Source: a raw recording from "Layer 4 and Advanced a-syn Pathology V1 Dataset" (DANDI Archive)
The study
Alpha-synuclein preformed fibrils, which seed Lewy-like aggregates, were injected into mouse primary visual cortex (V1), and neuronal calcium was imaged there in vivo, in layer 4 at 3-6 months and in Thy1-jRGECO1a mice at an advanced stage, 11-13 months.

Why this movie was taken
It is one of many runs collected to follow V1 activity; this one is a spontaneous run, with no stimulus listed, in live mouse 1218, 12 months after injection. The file does not say whether the mouse got fibrils or was a control. Two-photon imaging of jRGECO1a, a red calcium indicator in excitatory neurons that brightens when they fire; aggregates are not labelled. Left: fluorescence, fixed contrast. Right: same field, dF/F above each pixel's 30th percentile in this clip, black 0% to white +26%; fine speckle is noise and embossed edges are tissue motion. The clip is a 59.6 s excerpt (raw frames 937-1536 of 3000, 10 Hz), four raw frames averaged per frame (0.4 s), rigidly aligned and smoothed in time and space, so brief events are blurred. Bleaching is not corrected. Spatial scale and cortical depth are not given; the view may be rotated or mirrored.

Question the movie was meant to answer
During a spontaneous run, does calcium fluorescence change in this field, where and when, and are any changes local or shared across it?

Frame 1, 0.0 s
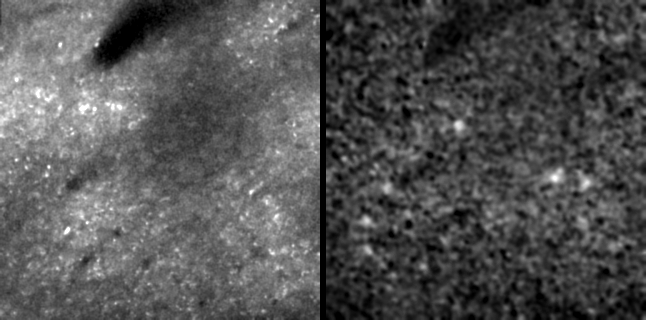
This is living mouse visual cortex, where Thy1-driven jRGECO1a sits in excitatory neurons and their tangled dendrites and axons. When a neuron fires, voltage-gated channels admit calcium; the sensor binds it and brightens, then fades over hundreds of milliseconds as pumps and buffers clear the calcium. With no stimulus listed, any activity should come from recurrent cortical and thalamic drive and the animal's arousal state. The run asks whether that drive recruits scattered cells or the whole network. It cannot by itself reveal synuclein effects, since aggregates are unlabelled and the treatment is not stated.

The unlabelled lumen of a probable blood vessel makes the elongated dark gap, and the dim tissue beside it probably lies in the shadow of overlying vessels. The diffuse glow elsewhere is mostly neuropil. Its small bright puncta may be sensor accumulated in lysosomes, as known for jRGECO1a in V1 (PMC4846379), or aged-tissue lipofuscin, so brightness alone does not mean firing.

At this moment activity works on two scales. The neuropil is mildly raised across the field, about 6% above its usual low level. Two neighbouring compact sites beyond the dim zone and one nearer the vessel stand clearly above it, with a few weaker sites elsewhere. These are probably somata or thick dendrites carrying calcium from recent spikes, already in progress as the clip opens.

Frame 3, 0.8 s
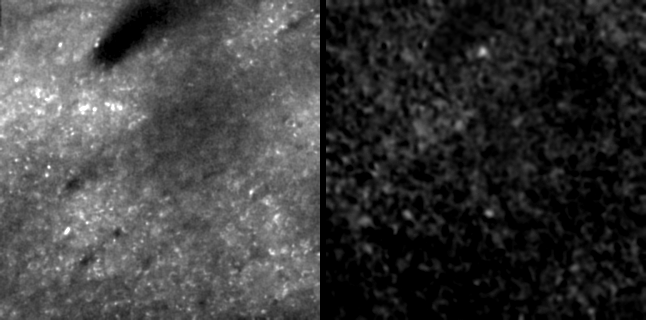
The field is coming down from a shared, modest rise in activity, while individual cells keep switching on and off. The two neighbouring sites beyond the dim zone fade over 0.8 s, the right-hand one first, at about the pace expected as spiking stops, calcium is pumped out and jRGECO1a releases it. The neuropil falls with them, by about 5% of its brightness, most strongly on the side of the field away from the vessel. Pooled dendritic and axonal input is probably waning together. The bright puncta, which should not follow calcium, dim a little too, so a slight shift in focal depth or a blood-volume change may add to the fall.

Against that fall, one compact site beyond the dim zone emerges by 0.4 s and persists, and another beside the vessel brightens by 0.8 s. Dimming alone cannot explain these, so they are probably separately firing cells or dendrites. A weak patch of neuropil near the bright puncta also stays raised, so the decline is uneven.

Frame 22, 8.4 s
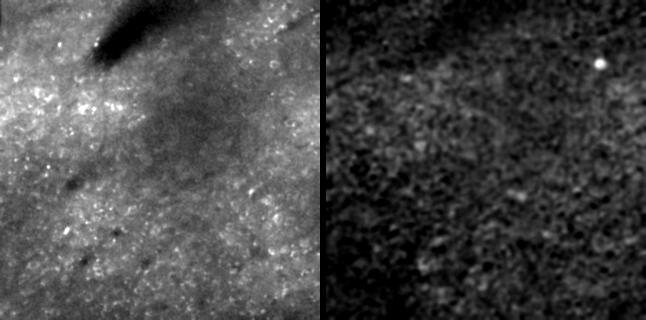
The network rises together every two seconds or so, in waves of different reach, while a changing set of cells fires above them. By 2.0 s neuropil brightens by about 5% across most of the field, least around the vessel; by 2.8 s it has fallen back. A second wave at 4.0-4.4 s has the opposite geography: tissue beside the vessel and in the far corner rises by 8-10%, the rest by only 3-5%. Brief volleys of shared input reaching local circuits unequally would do this, though a small tissue shift at 3.6-4.4 s leaves edges at the vessel and may contribute there. Weaker lifts follow at 6.0 and 7.6 s.

Compact activity partly rides on these waves. A tight group in the far corner, across the dim zone from the puncta, peaks with the second wave at 4.4 s and is nearly gone by 5.2 s, while sites with little neuropil rise around them brighten elsewhere. A pair beside the dim zone peaks at 7.2 s and leaves only a weak remnant 1.2 s later.

Now one cell dominates. In fluorescence it appears as a ring, as expected of a soma whose nucleus excludes the sensor, so this is probably a neuron that has just fired strongly, while the last lift is still subsiding around it.

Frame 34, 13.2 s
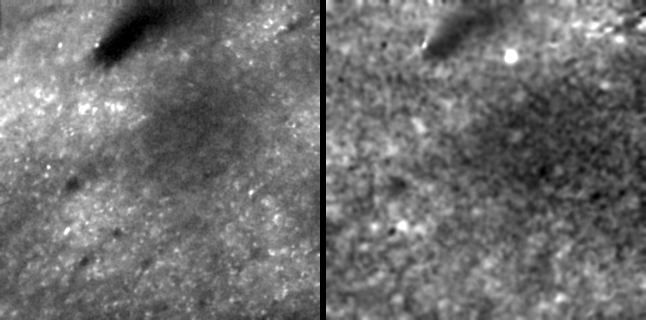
The network falls quiet, then much of the field brightens together, more strongly than in any earlier rise. The ring-shaped cell fades by 9.2 s, as expected of a brief burst whose calcium is then cleared. Neuropil stays near its floor through 10.4 s while isolated sites away from the vessel turn on in sequence, so a few cells probably keep firing without recruiting the rest. A shallow, featureless lift of about 4% crests at 11.2 s and subsides by 12.0 s.

By 13.2 s neuropil has risen by about 12% on average, most beside the vessel and in the far corner (14-16%) and least across the dim zone to its outer side (7-10%). An abrupt arousal change or movement, driving shared thalamic, recurrent and neuromodulatory input, is a likely cause. One compact site beside the vessel far exceeds its surroundings and is probably a strongly recruited neuron. Paired bright and dark edges at puncta and the vessel tip show that tissue also moved, so the cluster near the puncta is less certain. The puncta themselves hardly brighten, however, so a focal or light change is a minor part of the rise.

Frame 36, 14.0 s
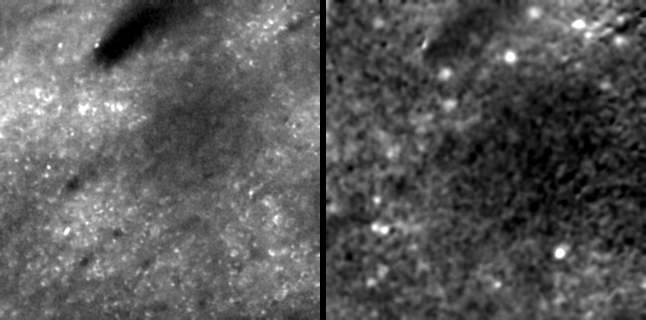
The shared rise peaks and collapses, leaving a sparse set of recruited cells. Neuropil is at its highest at 13.6 s, then loses about 40% of its rise across the field by 14.0 s, lowest in the dim zone and toward its outer side. This is not too quick for calcium clearance: in Thy1-jRGECO1a V1 neurons the signal halves in about 0.11-0.18 s once a response ends (PMC6181368). The bright puncta hardly dim over the same step, so waning synaptic input probably explains most of it, with only a small share from settling tissue.

Compact sites follow their own course. The cell beside the vessel stays the brightest in its region but loses over a third of its contrast. Two sites between the vessel tip and the dim zone, and one across the dim zone, brighten sharply at 13.6 s and still stand out when the neuropil has dropped; a shared dimming cannot produce that. They are probably neurons that spiked during or just after the volley, perhaps recruited by it, with calcium not yet cleared.

Next to one bright punctum, the raised spot shifts sides, so tissue movement likely explains part of that cluster; edge patterns make the far-corner sites similarly uncertain.

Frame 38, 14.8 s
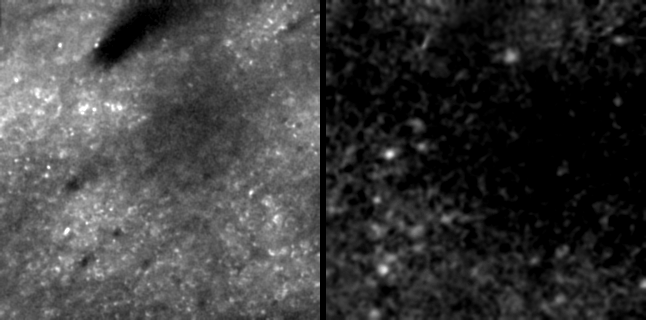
The shared volley is over, and firing passes to a different small group of cells. Neuropil keeps falling through 14.4 s and by 14.8 s is at or below baseline around the dim zone and its outer side, while a weak lift persists in tissue farthest from the vessel. Over the whole decline the tissue loses about 10% while the calcium-insensitive puncta lose little or nothing, so waning synaptic input and calcium clearance probably account for most of it, rather than extra blood absorbing light. The edge patterns at the puncta and far corner also fade as the tissue settles.

The recruited cells switch off at different rates. The two sites near the vessel tip are almost gone by 14.4 s, as expected when spiking stops cleanly, and the one across the dim zone follows by 14.8 s. The cell beside the vessel decays more slowly than the sensor does and is still visible, so it probably kept spiking at a low rate.

Against this fall, one site on the puncta side of the dim zone sharpens from a weak patch and holds through 14.8 s, and another beyond the puncta peaks at 14.4 s. These are probably neurons firing after the volley.

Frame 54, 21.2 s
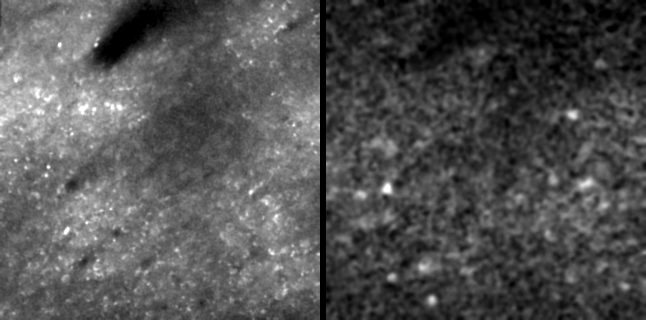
The network sinks to a low point, lifts broadly, then launches a volley that recruits selected neurons. At 16.0 s a weak rise persists only in tissue away from the vessel, with compact sites inside it; by 16.8 s almost the whole field is dark except for one isolated site, probably a firing cell. The tissue jitters at this moment, leaving streaked edges near the vessel, but the bright puncta do not dim with the neuropil, as they would if extra blood absorbed light. Lower neuropil activity is therefore a likely part of the trough. The recovery by 18.0-18.4 s is nearly as large as the later volley, about 5%, yet almost featureless; the puncta do not brighten with it, so diffuse input that drives few cells strongly is a fair reading.

Local activity stays sparse: a pair beyond the dim zone stands out at 19.2 s. At 20.0 s, with neuropil low again, the ring-shaped cell that burst at 8.4 s brightens once more, probably firing without the network. By 21.2 s neuropil rises by about 6%, least around the vessel, and several compact sites clearly exceed it. Two far from the vessel had been faintly visible earlier, but the strongest, beside a small dark spot, and one on the dim zone's outer side rise with the volley.

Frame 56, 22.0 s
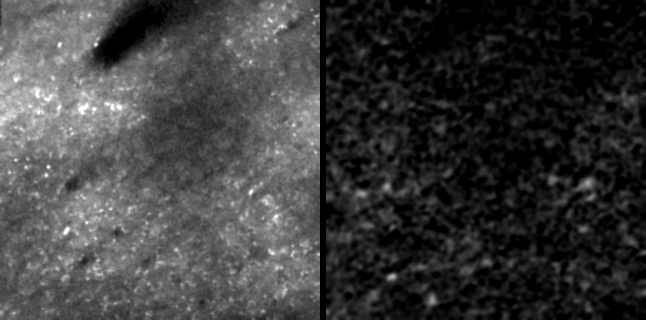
The network volley ends quickly, and the recruited cells switch off on their own schedules. Neuropil slips only modestly by 21.6 s, most clearly around the dim zone, then drops close to baseline across nearly the whole field by 22.0 s. Waning synaptic input probably starts the fall, and a drop this fast is within reach of jRGECO1a. The bright puncta also lose some brightness over the volley's decline, however, so a focal shift or blood-volume change probably adds to it, and the neuropil's timing should not be read as calcium clearance alone.

The cell on the dim zone's outer side has lost half its contrast by 21.6 s and is gone by 22.0 s. The one beside the small dark spot still peaks at 21.6 s and keeps about half its contrast at 22.0 s, so its spiking probably lasted longer or stopped later. Two sites far from the vessel and a pair beyond the dim zone also hold through 21.6 s and remain weakly above their surroundings, consistent with residual calcium. A dark streak beside the pair's brighter member means tissue movement may shape part of that signal.

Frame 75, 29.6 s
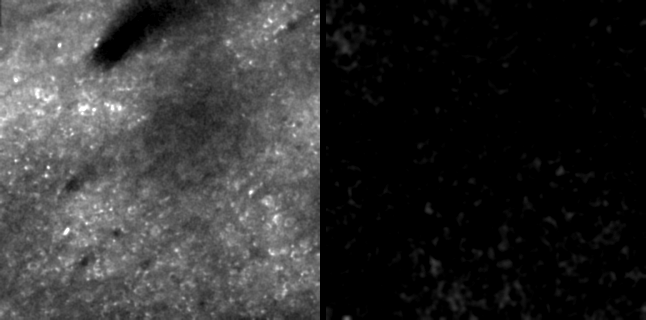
The network launches no strong volley; weak shared lifts and near-complete lulls alternate every two to three seconds, with a few local signals. The lifts at 23.2, 25.6 and 28.8 s reach only about 2-3% and contain few outstanding sites, unlike the earlier rise that recruited several cells. At 24.4, 26.8 and 29.6 s almost the whole field falls below baseline. The tissue barely moves through this stretch, and the bright puncta keep their brightness while neuropil loses 6-8%. Absorption by extra blood, a lamp fluctuation or a focal shift should have dimmed them too, so the lulls are probably shared pauses in ongoing neuropil activity.

The clearest local event comes at 26.0-27.2 s, when one compact site in the far corner stays bright through the second lull, probably a neuron firing while the network rests. The pair beyond the dim zone no longer stands out by 23.2 s, consistent with calcium clearance. A site far from the vessel stands out then, and a patch there is raised again at 28.4 s. Single sites beside the vessel tip at 23.2 s and beyond the dim zone at 25.6 s are probably briefly active neurons. On the dim zone's outer side, the ring-shaped cell brightens weakly again at 28.4 s.

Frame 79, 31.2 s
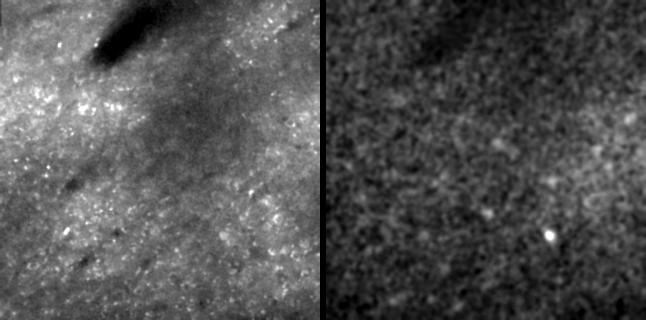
A new network volley begins, led by tissue on the outer side of the dim zone. Nearly the whole field sits at or below baseline at 30.0 s. A faint lift appears mainly on that outer side at 30.4 s, then neuropil brightens broadly by 30.8 s and further by 31.2 s, to about 10% there against 5-6% around the vessel. This gradient suggests that shared input drives local dendrites and axons unevenly. The bright puncta gain about half as much as the neuropil, so a small focal or light change may add to the field-wide part.

One cell beyond the dim zone, away from the vessel, brightens sharply at 30.8 s and more at 31.2 s, when fluorescence also shows a rounded body there. It is probably a neuron firing repeatedly, with calcium still accumulating. Weaker sites inside, beyond and on the outer side of the dim zone emerge more clearly by 31.2 s, several after this cell, so recruitment is selective and apparently staggered. Little edge pairing makes sideways motion an unlikely cause.

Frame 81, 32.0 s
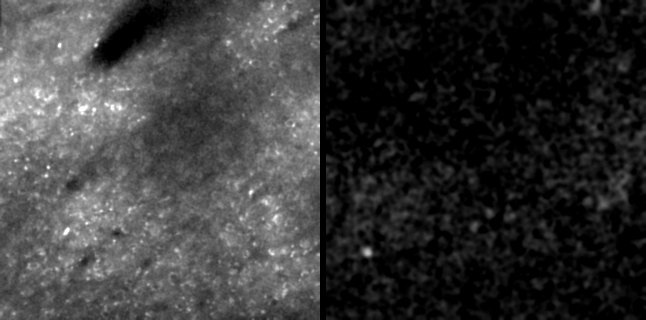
The network volley collapses, and firing passes to a cell that was barely active at its peak. Neuropil weakens by 31.6 s, then falls to or near baseline across most of the field by 32.0 s, with a faint lift left on the dim zone's outer side, where the volley began, and on the puncta side away from the vessel. This gentle-then-abrupt decline repeats the 21.2-22.0 s sequence. The tissue stays still, so movement is not needed to end it; waning input and calcium clearance are the likeliest causes, although the puncta dim slightly as well and some loss of light may add.

The dominant cell weakens at 31.6 s and no longer stands out by 32.0 s. Its contrast against its own surroundings collapses within one step, as expected of this fast sensor once spiking stops, so the broad dimming is not the reason. The neighbouring site nearer the dim zone barely changes at first, then leaves a weak remnant, so it probably stopped later.

Beyond the puncta, one compact site appears faintly at 31.6 s and sharpens as everything else falls. It is probably a neuron firing late.

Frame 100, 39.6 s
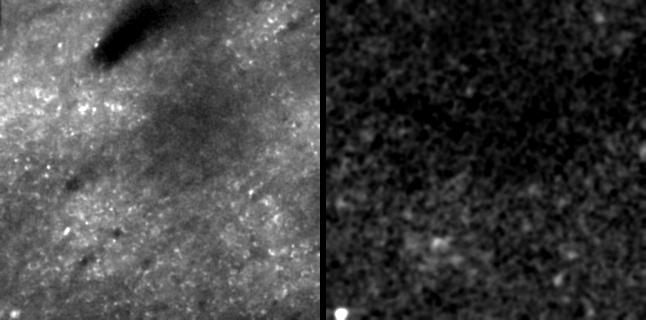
The network settles into a long low phase, rises moderately, then gives way to one very strong local event. Neuropil sinks gradually after the volley to its low point at 33.2 s. The ring-shaped cell on the dim zone's outer side stays bright through that low point, from 32.8 to 34.0 s, so this neuron probably fires while the network is quiet.

By 36.0 s neuropil brightens widely, by about 4% on average and 7% away from the vessel, with several compact sites on that side, consistent with a modest volley. The bright puncta neither gain in this rise nor lose in the decline after it, so light absorption by blood does not explain either. The lift contracts toward the puncta side at 37.2 s and is patchy by 38.4 s. One site far from the vessel stands out from 36.0 through 38.4 s, so this cell probably kept firing. The site beyond the puncta that was active at 32.0 s reappears at 38.0 s, suggesting a repeat burst.

From 38.8 s a rounded body at the field's far edge brightens, and by 39.6 s it is intense even in raw fluorescence. Puncta elsewhere stay put, so it is probably a neuron bursting, with a bright punctum inside its soma. A weaker site sits within raised neuropil nearby.

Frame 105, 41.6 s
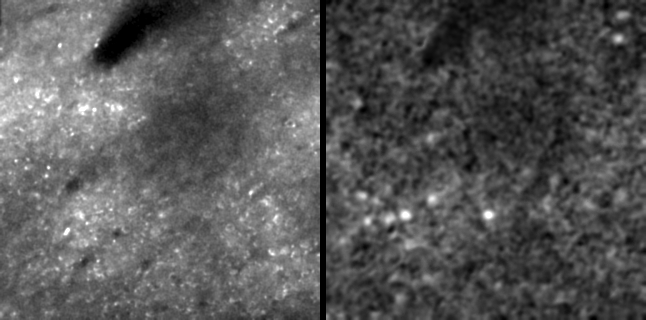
The network gathers another volley, following a sequence of cells that fire one after another. The bursting neuron at the field's edge stays intense through 40.4 s, weakens by 40.8 s and is gone by 41.2 s. It fades as neuropil rises, so broad dimming does not explain the loss; its spiking probably stopped and calcium was cleared.

Near the elongated bright punctum, one cell flashes at 40.0 s and fades. A neighbour lights at 40.4 s, peaks by 40.8-41.2 s and is almost gone at 41.6 s. The first cell returns at 41.2 s and strengthens, consistent with a second burst.

Neuropil lifts first beside the vessel by 40.8 s, unlike the volley that began on the dim zone's outer side, then brightens widely. As it does, a cell farther along from that group, several sites within it and two in the far corner emerge, probably recruited by shared input. Edge pairs at the vessel and punctum make its weakest neighbours uncertain.

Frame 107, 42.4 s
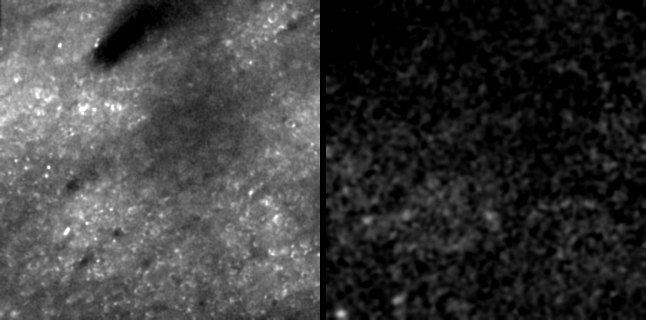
The volley collapses within 0.8 s, and firing passes to cells farther from the vessel. Neuropil has fallen sharply by 42.0 s, most around the vessel and dim zone, and by 42.4 s is at or near baseline there, with a weak lift left around the recruited group. That gradient argues against a uniform light change, and the bright puncta hardly dim while the tissue around them loses about 6%, which makes extra blood an unlikely main cause. Waning input and calcium clearance probably account for most of the fall, vessel side first, as in the rise. Tissue settling may add locally, since the edge pair at the elongated punctum fades too.

The recruited cells decay unevenly. The far-corner pair has nearly gone by 42.0 s, and the cell that flashed twice has lost some of its signal. The cell farther along and one beside the punctum outlast the neuropil, then leave weak remnants, so they probably stopped spiking later.

Two sites on the side farthest from the vessel strengthen against this dimming. The one at the field's edge, barely visible at 42.0 s, is now strongest, probably the neuron that burst there two seconds earlier, firing again after the volley.

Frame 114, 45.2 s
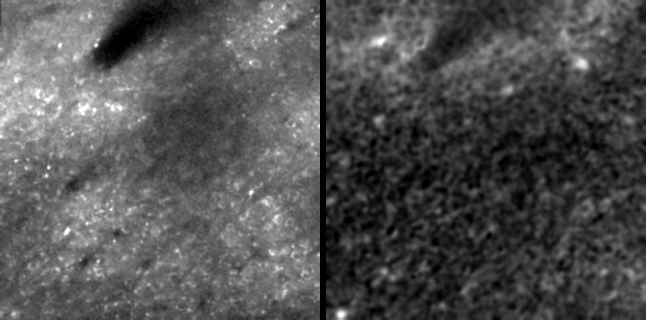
A new volley starts on the vessel side and advances into the rest of the field, after firing passes through a few separate cells. The neuron at the field's edge fades by 43.2 s. A pair beyond the dim zone, one member already faint then, brightens at 44.0 s and weakens at 44.4 s as the neuropil slips back to its baseline. Since the volley's peak the tissue has lost about 7% but the bright puncta little, so this lull fits reduced neuropil activity better than extra blood absorbing light.

By 44.8 s neuropil around the vessel and in the far corner has risen by 6-7% while the tissue farthest from the vessel is still at its floor; by 45.2 s the rise reaches about 10% near the vessel and 4-5% elsewhere. So uneven an onset suggests shared input reaching local circuits at different times. The tissue holds its position during this rise, although paired edges along the vessel mean a small tilt or focal shift is not excluded. One cell in the vessel-side tissue, faint at 44.4 s, leads this rise and now brightens in fluorescence too, so it probably fired early. Others emerge beside the vessel, and the edge neuron returns strongly, probably bursting again.

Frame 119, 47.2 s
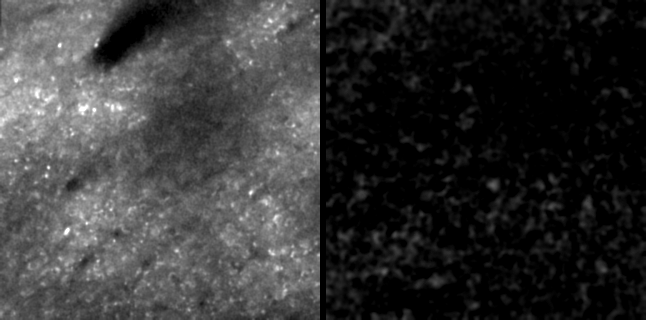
The volley reaches the far tissue as its vessel-side origin begins to weaken, and firing passes to cells there before the field darkens. At 45.6 s neuropil strengthens in the tissue farthest from the vessel while it already declines beside it, supporting a staggered spread. The early-firing cell in the vessel-side tissue has lost about a third of its contrast by then and is gone by 46.0 s. The edge neuron stays bright through 45.6 s, halves by 46.0 s and is gone by 46.4 s, so its new burst probably stopped with the volley.

A cell beyond the elongated punctum, faint at 45.2 s, flares at 45.6 s, peaks at 46.0 s and outlasts the neuropil through 46.8 s. That decline is slower than jRGECO1a itself, so spiking probably tapered rather than stopping at once. Another site farther across the field is clear by 46.0 s and fades similarly.

Neuropil sinks gradually, first on the dim zone's outer side, and is close to baseline almost everywhere by 47.2 s. Here the bright puncta dim almost as much as the neuropil and the tissue shifts slightly, so a focal shift or loss of light probably deepens this fall. One weak site at the dim zone's border away from the vessel survives it, probably a separately active cell.

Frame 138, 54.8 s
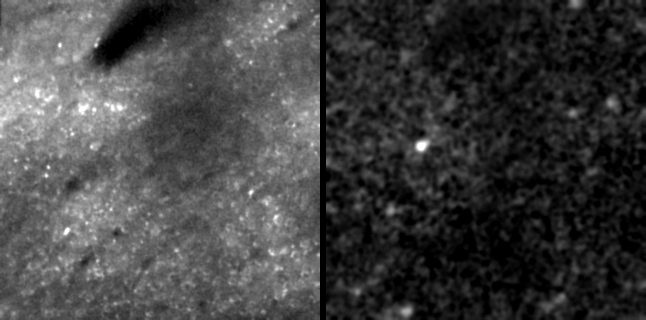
The network idles for several seconds, sinks into its most complete lull of this stretch, then rises with one dominant cell. The weak, broad lift near 48 s recruits little beyond one site far from the vessel. From 49.6 s it survives mainly as a patch on the dim zone's outer side, still present at 51.2 s, so shared input probably lingers locally there. Faint single sites near the puncta at 51.2 and 52.4 s differ in position, suggesting separate, weakly firing cells.

At 53.6 s almost everything lies at or below baseline, without a strong volley just before, so such lulls do not need a preceding volley. The field has also been dimming slowly, by about 3% over the minute, and the puncta dim a little on the way down, so slow drift probably deepens this one.

By 54.8 s neuropil has recovered by about 6% from that low, mostly on the puncta side, and the puncta do not share the rise, so it is probably renewed activity. Beside the puncta, a rounded body now brightens in fluorescence too, probably a neuron bursting strongly. Sites on the dim zone's outer side, at the vessel-side edge and far from the vessel suggest selective recruitment by a modest volley.

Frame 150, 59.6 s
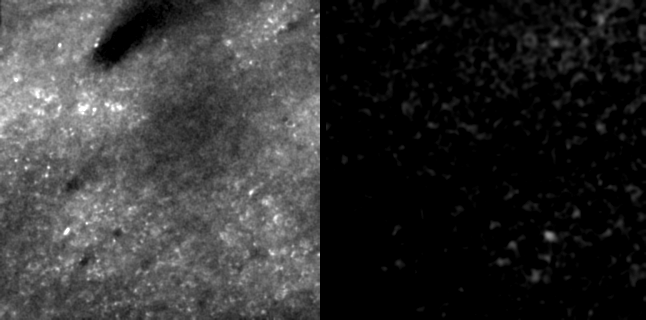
The network slides into another near-complete lull while firing passes among single cells, and the clip ends quiet. The neuron beside the puncta no longer stands out by 55.6 s, so its burst has probably ended and its calcium cleared. A cell at the edge farthest from the vessel persists through 55.6 s, when another flares briefly in dark tissue beyond the dim zone.

Beside the elongated punctum, the cell that flashed at 40.0 and 41.2 s lights again at 56.4 s and holds through 57.2 s, as a second on the puncta side strengthens. These probably fired independently of shared input, because neuropil is sinking unevenly, until by 58.0 s little remains above baseline except near the vessel-side edge. From the modest volley to this lull the tissue loses about 7% while the bright puncta lose nothing measurable. Lower neuropil activity is therefore a better explanation than extra blood, with slow bleaching or drift adding a little.

By 58.8 s neuropil recovers only faintly, and the soma beyond the dim zone that led the 31.2 s volley brightens almost as strongly as before, weakening by 59.6 s. Overall, spontaneous activity combines short shared rises and lulls with sparse firing by cells that return repeatedly, sometimes with the network and sometimes alone.

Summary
Excitatory neurons in this V1 field combine two kinds of activity. Shared input repeatedly raises calcium in the neuropil, the mesh of dendrites and axons, while individual cells fire on overlapping but separate schedules. Shared rises recur irregularly, about every three seconds (near 2, 4, 6, 8, 11, 13.6, 18.4, 21, 23, 26, 29, 31, 36, 41.6, 45.6, 48 and 55 s). Most reach 2-7% on average; the one at 13.6 s reaches 12%. Most large ones collapse within one or two seconds, as expected of this fast sensor, and each recruits only some cells. At 14.0 s several cells stay bright after the neuropil has fallen. At 31.2 s one neuron dominates. At 42.4 s late-firing cells appear as most tissue darkens. Single neurons also fire in near-silent tissue, as at 26.4, 33.6 and 58.8 s.

Broad lulls come between the rises, at 16.8, 24.4, 26.8, 30.0, 33.2, 53.6 and 58.0 s. In most, bright puncta that should not follow calcium keep their brightness while the neuropil loses 4-8%, so the lulls are probably mainly lower neuropil activity. They mark a low in ongoing activity, not proven silence. Slow dimming of about 3% over the minute deepens the later ones.

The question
Largely yes. Fluorescence clearly changes, and both scales are present. Local events are the firmest evidence: single sites far exceed their surroundings at 8.4, 14.0, 31.2, 39.6 and 54.8 s, several are resolved as rounded or ring-shaped somata, and some brighten while neuropil falls, as at 32.0 and 42.4 s. Shared changes are also clear, but their geography varies: vessel-side tissue leads or rises most at 4.0, 13.6, 41 and 45 s and least at 2, 21 and 36 s. Light loss or focus explains only a minority of the shared signal overall, since the puncta follow it at about a fifth of its size; it matters more at 0.8, 22.0, 31.2 and 47.2 s, and small tissue shifts mark 4.0, 13-14 and 16-17 s. Two other spontaneous clips, one from this mouse and one from another, fluctuate about as often and as much. Without known treatment or labelled aggregates, nothing here can be attributed to synuclein.

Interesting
1. The lulls look neuronal rather than vascular. Puncta hold steady from 22 to 30 s while neuropil swings by 6-8% in almost motionless tissue, and larger volleys are not followed by deeper troughs: the 12% rise precedes a shallower trough than the 3% rise at 23.2 s. Blood absorption can mimic activity in two-photon imaging (PMC12119086), so confidence is moderate. A calcium-insensitive fluorophore and electrical recording could test it.

2. Shared rises begin in different places: the dim zone's outer side at 30.4 s, and vessel-side tissue at 3.6, 40.8 and 44.8 s, reaching the far tissue 0.4-0.8 s later on the last two. Shared input may reach local circuits at different times, or as travelling waves. In mouse V1, stimulus-independent neuropil signals are usually coherent over at least 200 µm (PMC5519560). Confidence is low to moderate, since tilt could mimic spread. Faster, wider-field imaging with pupil and locomotion recording could test it.

3. The same somata return. The ring-shaped cell fires near 8.4, 20.4 and 33.6 s, weakly at 28.4 s; the edge neuron near 40, 42.4, 45.6 and 52.4 s; and the cell that dominates the 31.2 s volley fires again near 59 s with almost no shared rise. One neuron may thus join volleys and also fire alone. Confidence is high for repeated firing at the same places, low for any rule. Tracking segmented, neuropil-corrected somata across the full run would show whether membership is stable.

